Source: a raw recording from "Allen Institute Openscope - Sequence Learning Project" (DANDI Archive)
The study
Head-fixed mice on a running wheel passively watch three 2 s natural movie clips (A, B, C) while two-photon imaging records four visual cortical areas. Random-order sessions come before and after training on the fixed sequence A-B-C; the study asks whether neurons come to predict a learned sequence.

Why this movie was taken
One of many recordings, not chosen for what it shows; it may be uneventful. Random-order session, 3 earlier training sessions on record, 23 min in. Awake female, 132 days, Cux2-CreERT2;Camk2a-tTA;Ai93(TITL-GCaMP6f); anteromedial area (AM), 173 µm deep. GCaMP6f in upper-layer excitatory neurons brightens when a cell fires. Left: fluorescence, fixed contrast. Right: same field as dF/F against each pixel's clip median, 0% black to +65% white; flickering speckle is noise. 142 frames, 0-59.32 s, about 0.42 s apart, each averaging 4 raw frames; motion-corrected, smoothed; 1.21 µm pixels. Onsets (s): A 0.8, 8.8, 24.8, 28.8, 46.8, 58.8; B 14.8, 20.8, 22.8, 32.8, 56.8; C -1.2, 4.8, 16.8, 30.8, 42.8, 44.8, 50.8, 54.8; grey 2.8, 6.8, 10.8, 12.8, 18.8, 26.8, 34.8-42.8, 48.8, 52.8. Running (3 s means): 0 until 45 s, then 0-2 cm/s.

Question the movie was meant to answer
Which cells change brightness, when, and does this relate to clips, grey screen or running?

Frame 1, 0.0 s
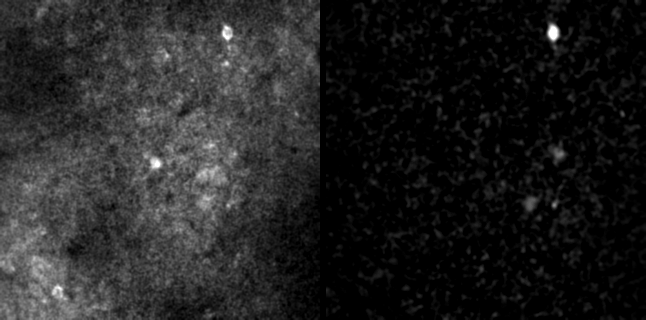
These are upper-layer (mostly layer 2/3) excitatory neurons in AM, a higher visual area that receives input from primary visual cortex and is also influenced by behavioural state. When such a neuron spikes, calcium enters through voltage-gated channels, binds GCaMP6f and raises its fluorescence within tens to hundreds of milliseconds. In mouse visual cortex GCaMP6f then falls to half in roughly 0.15-0.35 s on average (PMC4177405), so a 0.42 s frame blends recent spiking, and a signal held bright over several frames implies continued firing. Firing in layer 2/3 is typically sparse, and the experiment asks whether it follows clip content, grey screen or running, and, across sessions, whether training on A-B-C makes it predictive. Here the order is random.

The mouse is stationary and about 1.2 s into clip C. One neuron is strongly active: its soma, a bright ring around a dim nucleus that largely excludes the indicator, saturates the dF/F scale at 65% or more above its own median. Two fainter patches near the cluster of pale somata further down the field suggest weaker activity, or out-of-focus neuropil. The compact bright cell near the centre and the ring-shaped cell in the opposite corner show no matching dF/F rise, so their brightness is probably high baseline indicator or resting calcium rather than a current burst. Most of the population is near baseline. One frame cannot show whether the active cell is responding to C.

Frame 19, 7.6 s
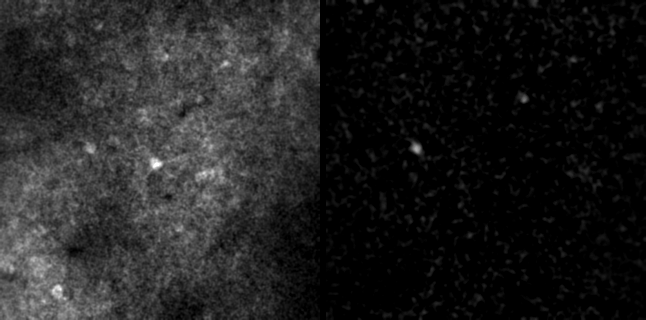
Different small sets of neurons fire and fall silent in turn, so activity stays sparse. The cell that saturated during clip C is nearly dark by 0.4 s, as expected once spiking stopped. A weaker patch beside the pale somata persists from C into A.

The strongest event in A is in a soma at one upper corner of the field: it starts to brighten about 0.5 s into A, saturates the scale at 1.7 and 2.1 s (0.9-1.3 s into the clip) and is back near baseline early in the following grey. That lag would suit a response to content within A, but one presentation cannot separate it from spontaneous firing. Near-silence follows at 3.8 s, in grey.

A neuron beside the dark, vessel-like profile then fires at 4.2 s, about 0.6 s before C returns. It dims, brightens again by 6.3 s in C together with a neighbour, and both fade as the next grey begins. Another cell further across the field lights up at 6.7 s, at the end of C, and is saturated at 7.2 s in grey. The vessel-side neuron's first firing clearly preceded C, and this pair was quiet late in the earlier C, so variable or spontaneous firing is as plausible as clip tuning. Running cannot explain it, because the mouse is still.

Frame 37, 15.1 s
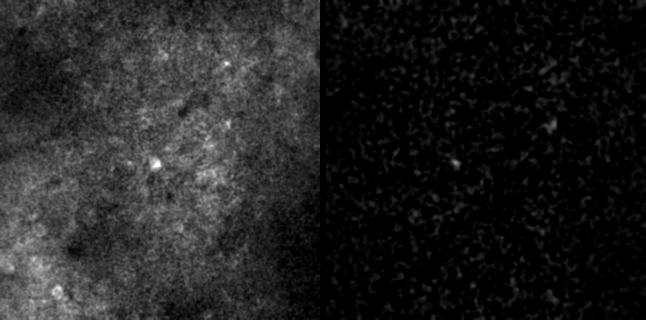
AM keeps firing in brief, changing groups of cells, but one of them has now repeated. The upper-corner soma that fired in the first A fires again in this one, saturating at 9.7 s, 0.9 s into the clip, and fading before grey; it was silent through the C and grey between. Two presentations with nearly the same lag make it the first real candidate for a response to content in A. Two small adjacent bodies near the opposite upper corner also light up late in this A, from about 1 s in, but did not do so clearly in the first.

Strong activity also comes in grey, without a moving image to drive it. The field is quiet at 11.4 s; by 12.2 s two neighbouring somata brighten strongly, and they fade by 13.9 s, when a different, scattered set is active, strongest at the upper edge. The mouse is still, so this is probably internally generated firing of quiet wakefulness.

A spot at a lower corner is lit both in A and in grey at 12.6 s, which argues against A-specific tuning if it is a cell. Two weak spots at 15.1 s, about 0.3 s into B, could be early responses or spontaneous. The neuron active at 7.6 s is back at baseline by 8.8 s.

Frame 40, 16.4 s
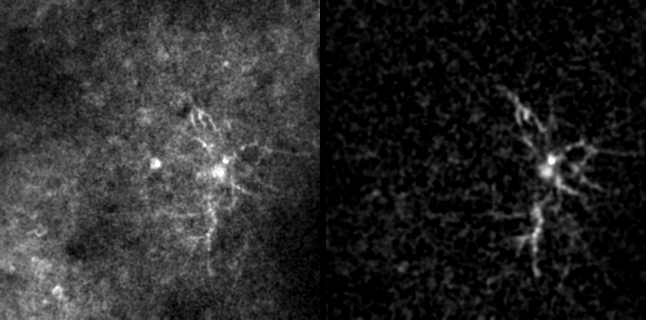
One neuron among the pale somata, or possibly two touching cells, builds up a very strong calcium signal that fills its dendrites as well as its cell body. Its branches are barely detectable at 15.6 s, recognisable at 16.0 s, and bright by 16.4 s, reaching tens of micrometres to over 100 µm. That reach is typical of a pyramidal cell's dendrites and far beyond an astrocyte's territory. The likely cause is a burst of spikes that back-propagate into the dendrites and open voltage-gated calcium channels there, perhaps aided by local dendritic spikes. The small bright spot touching the broader soma could be a thick dendrite crossing the plane or a second cell. A slight focal shift may add to how sharply the branches show.

The peak comes 1.6 s into B with the mouse still, so a response to later content in the clip is possible, but one trial cannot separate it from spontaneous bursting. The two weak spots at 15.1 s vanished by 15.6 s, so they were not sustained B responses.

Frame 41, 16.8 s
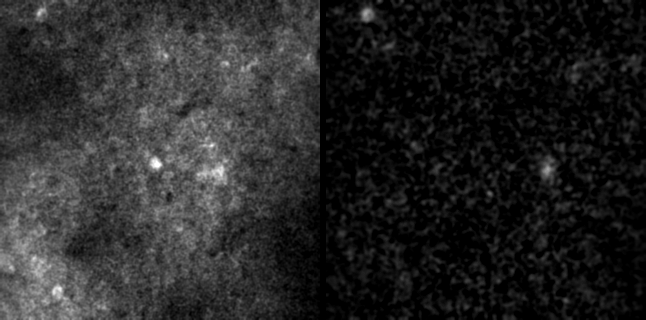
The branching neuron's signal collapses within one frame interval: its dendrites drop to background and only a patch about half as bright remains at the soma near the pale somata. Silence after a burst can explain this. GCaMP6f in visual cortex can fall to half in about 0.15-0.35 s on average (PMC4177405), and pumps and exchangers clear thin dendrites quickly. The gradual rise over about 0.8 s before it suggests that spiking built up over two or three frames, rather than a single volley. A small focal shift cannot be excluded from one event, but the static texture of the rest of the field, away from the active cell, is unchanged, so it is not needed.

Meanwhile the upper-corner soma that fired in both earlier As brightens moderately, outside A. It is about half as bright as in A and decays over the next second. C is only just starting, so this firing most likely belongs to the end of B or is spontaneous rather than C-evoked. It shows that the cell's preference for A, if real, is not absolute.

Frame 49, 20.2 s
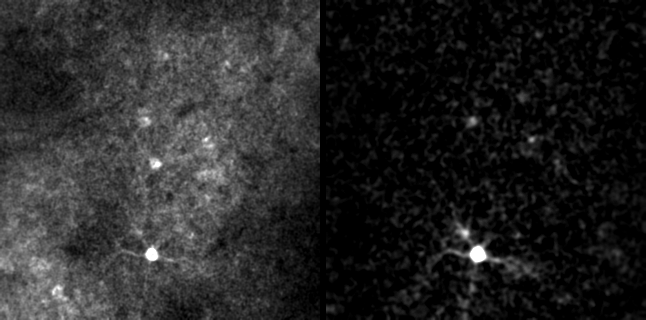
AM's upper-layer neurons continue to fire in brief, separate episodes, and the strongest one now falls in grey. About 0.4 s into C one soma lights up alone; by 17.7 s it has largely faded, and by 18.1 s another soma and a neuron at the lower edge, its dendrites included, are active. That neuron's branches fade by 18.5 s while its soma stays saturated, then dims by 18.9 s. Thin dendrites therefore seem to clear calcium faster than the soma, which supports reading the rapid dendritic loss at 16.8 s as the end of a burst.

After near-silence at 19.8 s, a different neuron saturates by 20.2 s, and its dendrites extend to both sides. Its soma had also fired, more weakly, at about 5 s around the start of an earlier C. This abrupt onset fits a spike burst with back-propagation into the dendrites. A smaller bright spot beside it may be another cell or a dendrite. Grey began 1.4 s earlier and the mouse is still, so spontaneous firing is most likely; a late offset response, or anticipation of B at 20.8 s, would need repeats.

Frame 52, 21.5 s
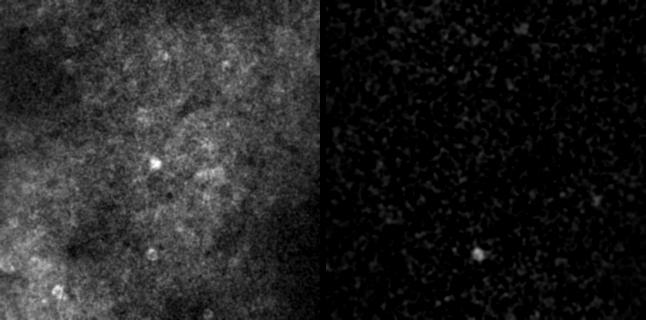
The neuron that burst in grey falls silent and clears its calcium, dendrites first and soma last. Its branches are almost gone by 20.6 s while the soma still saturates the dF/F scale. At 21.0 s the soma is still saturated but its dim nucleus starts to show in the raw fluorescence, and by 21.5 s only a weak ring at about half the ceiling remains. A soma held at the ceiling for 0.8 s outlasts a single GCaMP6f transient, so it probably kept spiking after its dendrites had dimmed, although the ceiling hides any early decline. Thin dendrites have more membrane per volume, so pumps probably empty them sooner.

The spot beside it becomes a dim, roughly soma-sized patch at 20.6 s before fading, so it is more likely a second, weakly active cell than only a dendrite. Two other cells, the one beside the vessel-like profile and one above the compact bright cell, also brighten modestly at 20.2-20.6 s, still in grey.

B began at 20.8 s, but no neuron clearly joins in its first 0.7 s. The burst therefore preceded B, and this repeat shows no strong early response; later content remains untested.

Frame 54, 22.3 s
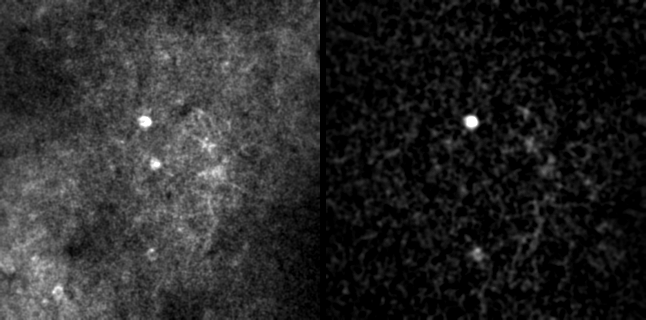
A new neuron fires strongly in the second half of B, and fine processes near the pale somata light up with it. This neuron's soma, above the compact bright cell, shows a faint ring of dF/F 1.1 s into B and saturates the scale by 1.5 s, a fast rise that fits a spike burst. It had also been modestly active in grey, about 2 s before. The mouse is still, so running is not the cause.

The processes, including one running about 100 µm away from the pale somata, appear only at 22.3 s. They are probably dendrites of the branching neuron seen at 16.4 s, which was also about 1.6 s into B. This near-match in clip phase makes a response to later B content worth testing. However, the dendritic signal is weak, roughly a third of the 16.4 s burst, and diffuse brightness rises across the whole field in the same frame, so shared neuropil activity may contribute.

The earlier burst cell brightens slightly again. B restarts at 22.8 s, offering another test.

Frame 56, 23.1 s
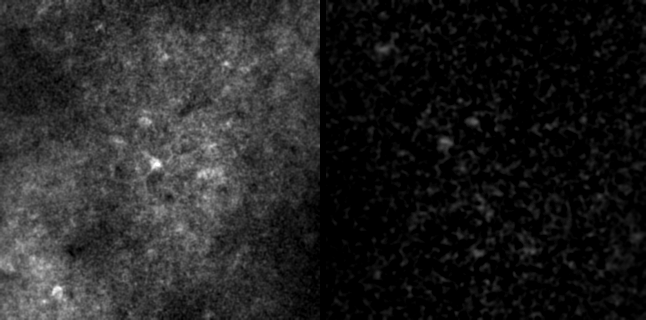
The neuron that fired late in B falls quiet just as a neighbour takes over, so activity passes briefly between nearby cells before the field is nearly silent. At 22.7 s the first soma has dropped from saturation to a weak ring around its dim nucleus, and a second soma, a few tens of micrometres away, is active; by 23.1 s both are faint. The second soma's signal began to rise at 22.3 s and peaked around the end of the first B, so the B that began at 22.8 s did not start it.

Both somata lose most of their signal in about one frame interval. That is ordinary here: other somata across the field do the same once they stop firing, as expected for GCaMP6f, and no focal shift is needed. The fine processes around the compact bright cell are its own resting dendrites, visible faintly at other times too.

The branching neuron's dendrites are dark again, which fits a brief, weak event at 22.3 s. No strong response appears 0.3 s into the new B; a weak patch near an upper corner was already faintly present at 22.7 s.

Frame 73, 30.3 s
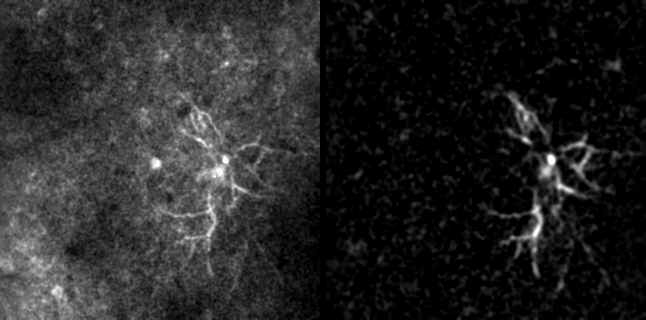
Two large neurons burst with calcium filling their dendrites, and the upper-corner cell fires in both presentations of A. The first burst comes 0.8-1.2 s into the second B: a soma below the compact bright cell lights up at 23.6 s with branches reaching about 80 µm, and is fading by 24.4 s. It was silent in both earlier Bs, so this is one event, not a reliable B response. The branching neuron stays dark through that B, so the late-B idea from 22.3 s loses support.

The upper-corner cell shows a partial signal at 24.7 s, as A begins, then saturates at 25.7 s, 0.9 s into the clip. In the next A it saturates again at 29.9 s, 1.1 s in, and is nearly dark by 30.3 s. It has now fired strongly in all four As, at 0.9-1.1 s each time, and only moderately elsewhere, at the end of two Bs. The mouse is at rest throughout, so a response to content in A is the best explanation.

By 30.3 s the branching neuron fires strongly again after complete silence, 1.5 s into A. The compact spot saturates, and branches radiate from it over more than 100 µm. The spot outshines the broader soma and sits where branches converge, so it is probably a thick dendrite, perhaps the apical trunk in cross-section. Static structures elsewhere keep their appearance, so a burst with dendritic calcium entry explains this better than a focal shift.

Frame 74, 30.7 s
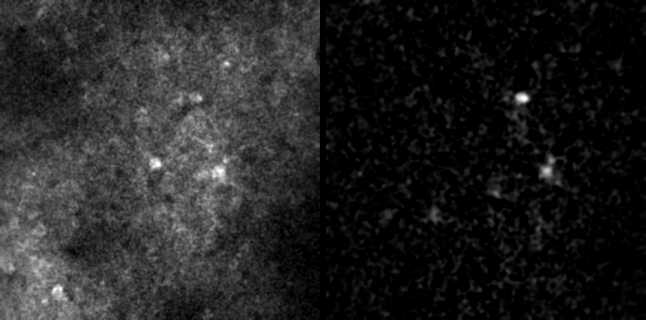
The branching neuron loses its dendritic signal within one frame interval, while its broader soma stays moderately bright, just as a different neuron becomes active. This repeats the dendrites-first order seen after 20.2 s, which fits spiking having stopped and thin branches clearing calcium sooner than the soma. The adjoining spot falls from near saturation to about a third in 0.4 s, while the soma dims only slightly and then fades over the next second. A thick dendrite may clear faster than a soma, having more membrane for its volume. A very small focal change cannot be excluded, but the static texture elsewhere in the field does not change with the burst.

The newly bright, roughly soma-sized body lies beside the dark vessel-like profile, close to but apart from the faded upper branches, about 90 µm from the branching soma. It is a second neuron's soma, at the same place as the cell active at 4.2-6.3 s. It lights up within one frame of C onset, at the very end of A, and a frame pools 0.42 s of activity, so late-A, early-C or spontaneous firing all remain possible. The mouse is still.

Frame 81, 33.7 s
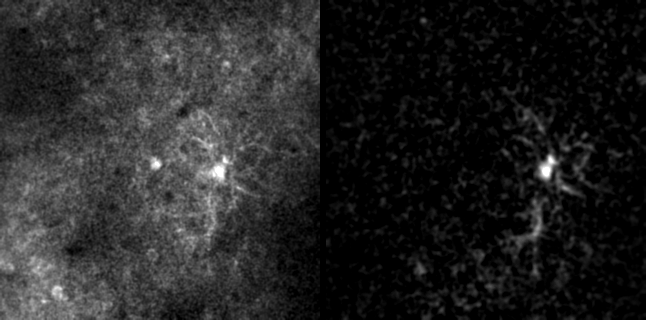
The branching neuron fires another strong burst, and this time its dendrites are brightest before its soma. It had faded to baseline by 31.6 s and was still silent at 32.8 s. At 33.2 s calcium fills branches in several directions; by 33.7 s they dim while the broader soma rises close to saturation, overtaking the adjoining spot. Thin dendrites probably load and clear calcium faster than the larger soma after back-propagating spikes, with local dendritic spikes possible.

The burst comes about 0.4 s into B, against 1.6 s into B and 1.5 s into A before. With no consistent phase and the mouse still, spontaneous bursting remains likeliest, although all the strong bursts so far have fallen within clips rather than grey.

The neuron beside the vessel-like profile saturates at 31.1 s, holds most of that signal until 32.0 s, then drops by 32.4 s. This outlasts a single GCaMP6f transient, so it probably kept spiking through most of C. It is the cell active at 4.2-6.3 s and has now fired around two Cs; it also fired briefly in grey at 20.6 and 26.9 s with no C following, so anticipation of C is a poor explanation.

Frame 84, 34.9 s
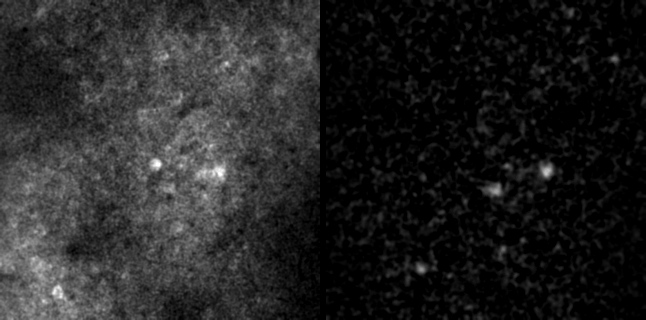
The branching neuron sustains its burst for about another half second, then falls toward quiet. At 34.1 s its soma and the adjoining spot are bright, the soma saturated, and its branches are again extensive, so the dendrites had not finished loading at 33.7 s; renewed spiking could have refilled them. By 34.5 s the branches are gone and the spot is a faint remnant, while the smaller soma signal is still strong, fading over the next second and more. Slow somatic decay after fast dendritic loss fits calcium clearance once spiking stops, with thin branches emptying first. The vessel-like profile looks longer at this moment only because the bright branches crossing one end of it have gone dark; elsewhere the field does not change, so no focal shift is needed.

A second neuron, below and between the compact bright cell and the pale somata, is modestly active at 34.1 s and brighter at 34.9 s, and another toward a lower corner is weakly active. Grey began only at 34.8 s and the mouse is still. The first neuron's earlier signal argues against an offset response and leaves late-B or spontaneous firing.

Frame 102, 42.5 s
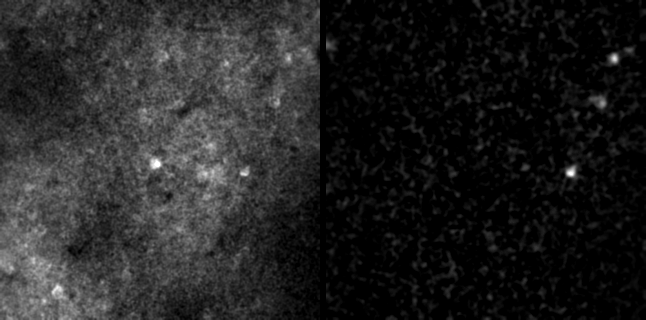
AM's upper-layer neurons fall largely, though not completely, quiet during the long grey period, then a small group fires again before any clip returns. The branching neuron and its recently active neighbour are near baseline by 36.2 s, as expected once spiking stops and calcium is cleared. A thin process near an upper corner is faintly lit then, and a lone cell across the field brightens weakly at 37.4 s. One small body below the pale somata flashes strongly at 38.3 s for a single frame, and a spot at the field's edge lights at 40.4 s. The rest of the field is nearly dark from 38.7 to 41.2 s, the longest lull so far.

Two bodies near an upper corner light up by 42.1 s, and by 42.5 s a compact one beside the pale somata joins them; the branching neuron itself stays quiet. Grey lasts until 42.8 s, so C did not start this, and the mouse is still. Spontaneous firing is likeliest, perhaps from shared input or a change in arousal; anticipation cannot be tested from one event.

The upper-corner body lit here also showed a weak spot at 34.9 s. It lies beside, but not exactly on, the pair that fired late in the A near 10 s, and it is far from the opposite-corner cell that fires in A, which stays silent throughout the grey.

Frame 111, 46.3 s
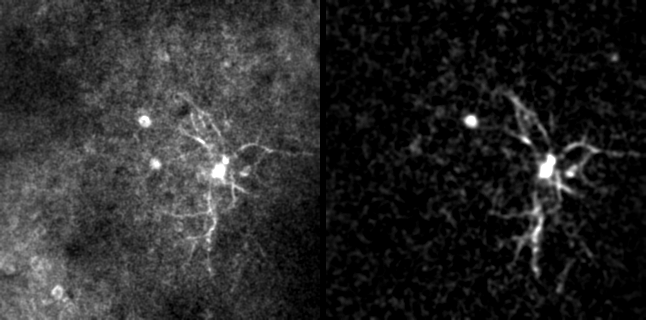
The branching neuron fires its most extensive burst yet: silent at 45.4 s, by 46.3 s it has calcium saturating its soma and adjoining spot and filling dendrites in nearly every direction. Back-propagating spikes, possibly with local dendritic spikes, probably drive this. A slight focal change could sharpen the branches, but the compact bright cell stays in view. Another soma saturates above that cell, probably the one that fired alongside these dendrites at 22.3 s, which hints at shared input.

This is 1.5 s into C, yet the neuron was silent at 44.6 s, 1.8 s into the previous C, so C content alone is a poor explanation. Slow running was absent before 45 s, so arousal or locomotor drive is now possible, though earlier bursts occurred at rest.

The compact cell active in grey at 42.5 s stayed saturated through most of the first C, then decayed to a faint remnant by 45.4 s. C may have prolonged its firing but did not start it. Its renewed signal may be spiking or an overlying dendrite.

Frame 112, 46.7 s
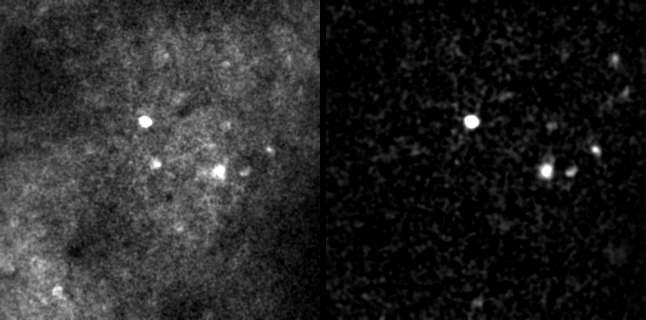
The branching neuron again loses its dendritic signal within one frame interval while its soma stays saturated, and the cell above the compact bright cell intensifies. That second cell's raw fluorescence changes from a ring to a filled disc, which fits continued spiking as its signal reaches the ceiling.

Rapid calcium clearance from thin branches after spiking stops probably explains the dendritic loss, because this is now the same order as in the bursts at 30.3 and 34.1 s. The adjoining spot drops from near saturation to about a quarter in 0.4 s, as it did then. The vessel-like profile regains its usual length only because the bright branches crossing it have faded, and static structures elsewhere do not change, so brain movement at the start of slow running is not needed as a cause.

The compact cell beside the pale somata stays moderately bright without the branches, so its renewed signal at 46.3 s was its own rather than only an overlying dendrite. A new bright spot sits where a branch had forked, and could be a small cell or a dendritic remnant. All this precedes A, which begins at 46.8 s; late C, spontaneous firing or running onset remain possible.

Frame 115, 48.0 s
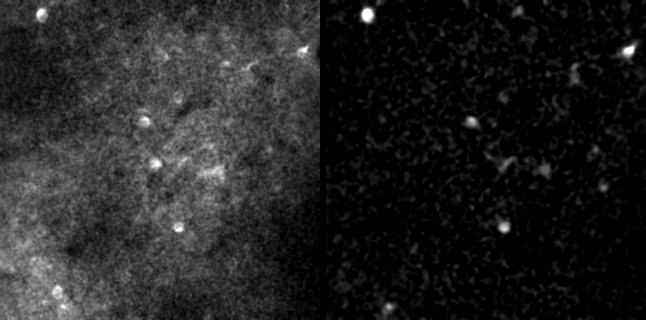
Upper-layer activity hands over from the late-C cells to a new group within A. The neuron above the compact bright cell decays from saturation to a weak ring over about 1.3 s, and the branching neuron's soma fades alongside it, as expected when spiking slows and calcium is cleared.

At 0.3 s into A no new cell is clearly active. By 0.7 s the upper-corner soma saturates, as it has in every A so far: five presentations out of five, each time brightest between about 0.7 and 1.3 s into the clip. Outside A it has reached only moderate brightness, at the end of two Bs. So regular a lag, absent from the Cs and grey, fits a response to particular content within A, and four of the five came with the mouse at rest, so running does not explain it. A much weaker body at the upper edge rises with it in the same As.

A neuron well below the compact bright cell also lights up at 0.7 s, and a soma near the opposite upper corner saturates at 1.2 s. That second corner cell was also active late in the A near 10 s, but only weakly or not at all in the others, so its link to A is looser. The lower neuron was quiet in the earlier As.

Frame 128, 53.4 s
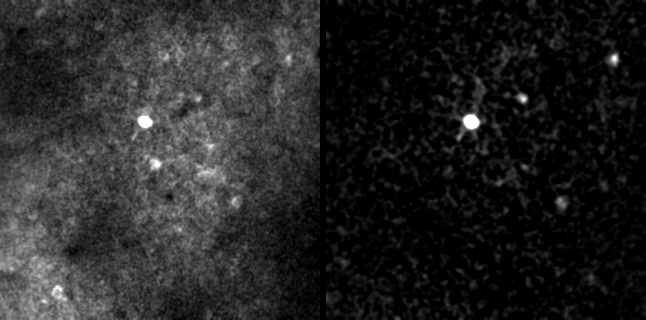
Sustained firing in one neuron spans grey and C, then another bursts as the next grey begins. The A group falls silent: the corner soma that fires in every A is dark by 48.8 s and the opposite one fades by 49.6 s, and neither relights during C.

The soma beside the vessel-like profile is weakly active from 48.8 s, saturates at 50.1 s, about 0.7 s before C starts, and stays at or near the ceiling until 53.0 s, just after C ends, fading after that. Such a plateau, far longer than GCaMP6f decay, implies repeated spiking for about three seconds. It is the cell active around two earlier Cs. C may prolong its firing but does not start it. It also fired in grey with no C following, and stayed silent in other Cs, so spontaneous firing is more likely than anticipation.

A cell on the far side of the field lights up 0.5 s into C, as it did 0.4 s into an earlier one, and weaker signals appear near an upper corner and below the pale somata. By 53.4 s the neuron above the compact bright cell saturates, with calcium in its proximal dendrites. It was quiet 0.2 s before C ended, so a clip-offset response or spontaneous burst is possible. A body near an upper corner, close to where others fired at 42.5 s, is active in the same grey. The branching neuron stays quiet, weakening the shared-input idea from 46.3 s.

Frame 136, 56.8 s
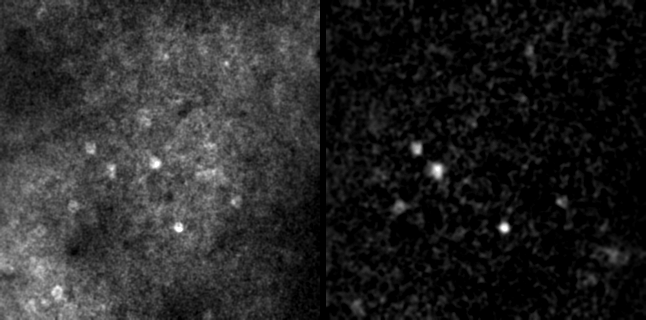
AM's activity passes from a grey-period burst to several neurons active in turn during C. The neuron above the compact bright cell loses its dendritic signal first, stays saturated until about 55.1 s, then dims and is near baseline by 56.0 s, so C did not sustain it.

The soma beside the vessel-like profile is silent at 54.7 s, partly bright 0.3 s into C, saturated by 0.7 s and nearly dark again by 56.8 s. Here its rise follows C onset, so my view that C does not start its firing was too firm. A C response is plausible but unreliable, since the same cell was silent in other Cs and has fired in grey. A soma on the far side of the fading neuron is already bright 0.3 s into C; this is the cell that also fired 0.4-0.5 s into two earlier Cs, but it missed others and fired in grey, so it is only a weak C candidate. A neighbour below it and another near the pale somata are bright by late C.

A compact cell lit at 56.8 s, just as B begins, sits where a neuron fired within the A at 47.5 s, so it is tied to no single clip. The wheel is essentially still through this period, so running does not account for the activity.

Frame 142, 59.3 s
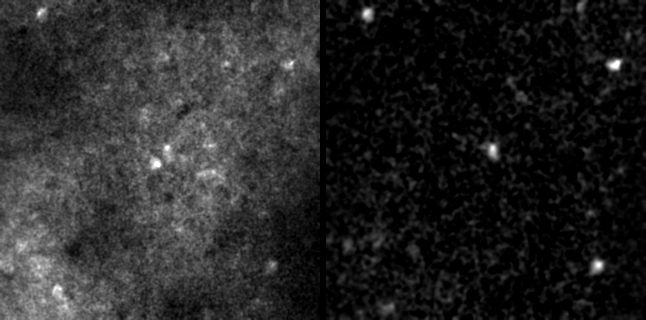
The group of neurons active in late C stops firing and clears its calcium, then a new group starts late in B and continues into A. The late-C somata stay bright at 57.2 s, dim together at 57.6 s and are dark by 58.1 s, an ordinary GCaMP6f decay. The compact cell lit as B began follows the same course, so B did not sustain it. A small body beside the compact bright cell joins briefly at 57.2 s.

At 58.5 s, just before A, the soma beside the vessel-like profile lights up, with weak signals in the corner cell that fires in every A and at the lower edge. All three strengthen by 58.9 s. The vessel-side soma is near baseline by 59.3 s, a fast but not unusual loss for GCaMP6f. The corner cell saturates at 58.9 s, only 0.1 s into A, earlier than in the five previous As. It has also brightened as two other Bs ended, so this early part may be a separate, weaker late-B response, and the recording stops before its usual A phase has passed.

By 59.3 s a cell near the opposite upper corner saturates, a cell at a lower corner appears, and the body beside the compact bright cell strengthens; it lies some 40 µm from the neuron that burst at 53.4 s and is a different cell. The vessel-side cell's firing in late B further weakens its C tuning. Slow running may have resumed and could contribute.

